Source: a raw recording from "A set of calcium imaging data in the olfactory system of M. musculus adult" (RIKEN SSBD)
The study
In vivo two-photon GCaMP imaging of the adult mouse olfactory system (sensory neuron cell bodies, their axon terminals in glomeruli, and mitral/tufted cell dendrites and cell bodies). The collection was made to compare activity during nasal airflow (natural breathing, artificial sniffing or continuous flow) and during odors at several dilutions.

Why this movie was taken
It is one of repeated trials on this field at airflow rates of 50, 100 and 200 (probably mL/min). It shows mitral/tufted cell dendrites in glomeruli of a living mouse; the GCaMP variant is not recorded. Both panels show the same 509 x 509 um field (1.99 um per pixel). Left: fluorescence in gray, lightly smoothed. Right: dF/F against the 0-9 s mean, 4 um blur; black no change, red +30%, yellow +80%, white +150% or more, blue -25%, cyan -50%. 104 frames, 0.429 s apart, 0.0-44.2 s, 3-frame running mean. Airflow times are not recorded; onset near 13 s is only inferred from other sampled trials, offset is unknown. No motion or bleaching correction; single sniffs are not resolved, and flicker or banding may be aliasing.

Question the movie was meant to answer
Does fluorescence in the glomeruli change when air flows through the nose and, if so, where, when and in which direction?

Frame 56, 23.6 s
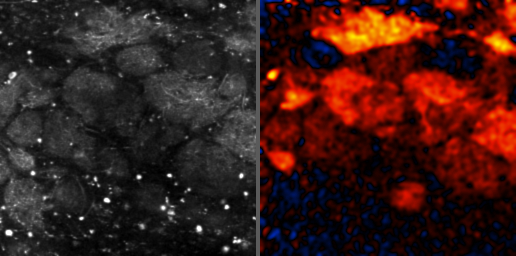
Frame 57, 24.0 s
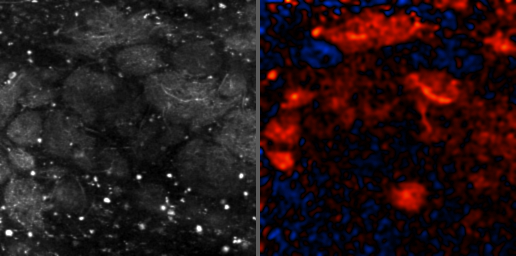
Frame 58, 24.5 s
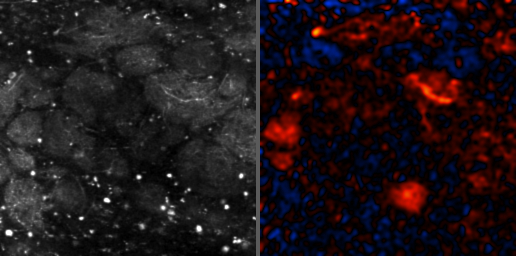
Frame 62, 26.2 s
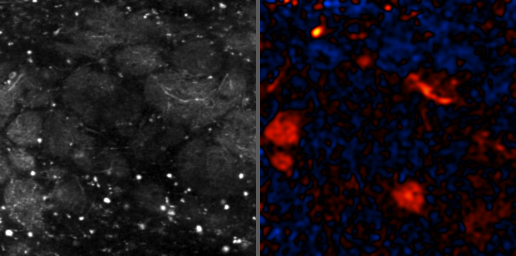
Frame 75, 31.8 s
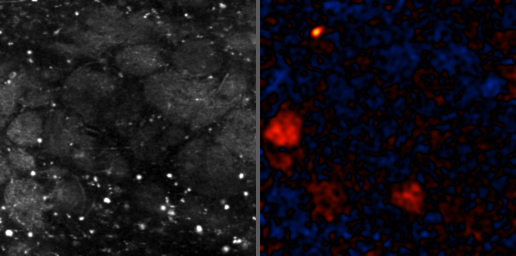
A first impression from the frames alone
One glomerulus responds mainly after the airflow response ends. Seen: this glomerulus rises only 10-15% while most of the field peaks. It climbs as the others collapse (from 23.6 s), reaches about 44% near 29.2 s, and stays raised with secondary upturns (near 37.3 s) to the end. A second rise about 5 s after the collapse cannot be leftover calcium. The notes say it repeats in other trials and flow rates. Known: mitral/tufted tufts can be held down by periglomerular inhibition, and olfactory off-responses exist. Inference: it could be release from inhibition, a receptor channel driven by flow offset or resumed breathing, or late slow excitation. Rejoining natural breathing after forced flow could produce this and has not been separated.

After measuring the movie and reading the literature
One smell-map module activates after nasal airflow stops
In an odor-processing area of one mouse's brain, nearly every module lights up when air flows through the nose, but one barely reacts until about the time the flow seems to stop, then rises for some 3 to 6 seconds and fades, in all six recordings checked at three flow rates.

The test that would settle this, varying the flow duration, is not in the dataset, so a link to flow offset is inferred. What is seen is firm: in 6 of 6 movies of one field in one mouse, a glomerulus that barely joins the airflow response brightens late.

When air starts at about 13 s almost the whole field lights up. In the main movie this glomerulus gains about 13% while its right neighbour gains 218%, and part of that may be neighbour light. It then stays at 6-9%, climbs from about 23 s to 64% at 29.2 s, and falls to half by about 32 s. Late means across movies are 26-46%, against at most 3.3% in equal baseline windows. The glomerulus brightens as a whole, while neighbours and nearby puncta do not, and image shifts are at most 0.3 px. Averaging blurs the start by about 0.4 s and display scaling changes the size (peak 48% without gamma inversion), but neither creates the event.

At rate 200, half of the first step comes within 0.25 s of half of the field's fall in 4 of 4 trials. Against exact locking, the single rate-100 movie rises 0.9 s before the fall, and hinge fits put a slow start as early as 20.8-22.9 s in five movies. A fixed delay after onset therefore remains possible.

Release from inhibition is untested. In the single rate-50 movie the large neighbours are at baseline by about 18-21 s, yet the rise waits until about 24 s, so their collapse is not a sufficient trigger. One still-active glomerulus does fall at that moment in that movie, but not in the rate-200 trials. Bleed-corrected levels during flow are slightly below baseline in 2 of 6 movies and slightly above in 4, so there is no consistent suppression. Receptor-specific input, local inhibition, unseen glomeruli and resumed breathing remain.

OFF responses to odors are known: distinct mitral/tufted glomeruli after odor in PMC13066794, and 2% of responding glomerular regions in PMC3578271, which varied stimulus duration in OFF cells. Sniff changes can mimic them (PMC3610170). What is left as new is an OFF-type glomerulus with airflow and no stated odor; the probable source paper could not be opened and may show it.

Verdict: a solid, repeatable, probably offset-related example of a known response class, cause unknown. Varying flow duration with nasal pressure logged would separate offset from delay and breathing; imaging sensory axons in the same glomerulus would separate nose from bulb.

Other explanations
1) Fixed delay of about 10 s after onset (slow excitation, late trace odorant): about 20%. For: flow duration appears constant, and 100_2 starts early. Against: step coincident with the field's fall in 4 of 4 rate-200 trials. Not separable here. 2) Return of natural breathing after forced flow: about 15%. For: breathing not recorded. Against: the glomerulus is flat before flow, so a rebound would be needed; not applicable if the nose was disconnected from the lungs, which the record does not say. 3) Release from lateral inhibition (a mechanism that could underlie offset locking, not an exclusive rival): about 25%. Against: 50_3. For: in 50_3 the glomerulus at (148,196) falls at 24.66 s, as this one rises (24.60 s), so inhibition from it or from unseen glomeruli is possible there. Against that: in the rate-200 trials it does not fall at that time while the late glomerulus rises. 4) Motion, focus, bleaching, bleed, averaging or display: under 3%. The 3-frame mean can blur the start by about 0.4 s and gamma or offset can change its size, but neither can make a 10 s rise in one glomerulus. 5) Spontaneous fluctuation: under 2%; same time in 6 of 6, baseline SD 2-5%.

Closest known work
Nearest: PMC13066794 (opened), two-photon GCaMP6f of mitral/tufted glomeruli in awake mice; different glomeruli active during and after odor, rebound after suppression, long persistence. Same: cell type, compartment, OFF kind. Differs: odor, awake, natural breathing. PMC3578271 (opened): OFF responses in 3% of responding juxtaglomerular cells and 2% of 91 responding glomerular regions; varying odor duration showed the OFF cells follow offset. Differs: odor, mixed OGB-1 or Fura labelling; it has the duration test that is missing here. PMC3610170 (opened): apparent odor-offset responses in awake mice can come from sniff bursts; supports the breathing rival. PMC8059884 (opened): mitral/tufted suppression is nearly always mirrored in glutamate input; favours input-side readings but does not test airflow offset. PMC3027679 (opened): odor response versus nasal flow rate in rats; no match for the offset terms searched. PMC11908152, PMC8007577 (opened): no airflow-offset result in passages searched. Left as new: an OFF-type glomerulus with airflow and no stated odor.

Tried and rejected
Rejected as causes: drift, duplicated frames, saturation; neighbour bleed, puncta brightness, pattern change; baseline fluctuation; gamma display. Uniqueness search: this glomerulus (766 px) and a small weak patch near (216,216) (44 px, 8-22% late) met the late-rise criterion in at least 5 of 6 movies. The glomerulus at (148,196) is active late but already during flow, so it is not OFF-type. My first statement that onset lies within 1-2 s of flow end in 5 of 6 mixed estimators; it is replaced by the single-estimator comparison. Not possible: flow-duration, no-flow, pharmacology and sensory-axon tests. One further literature search was refused.

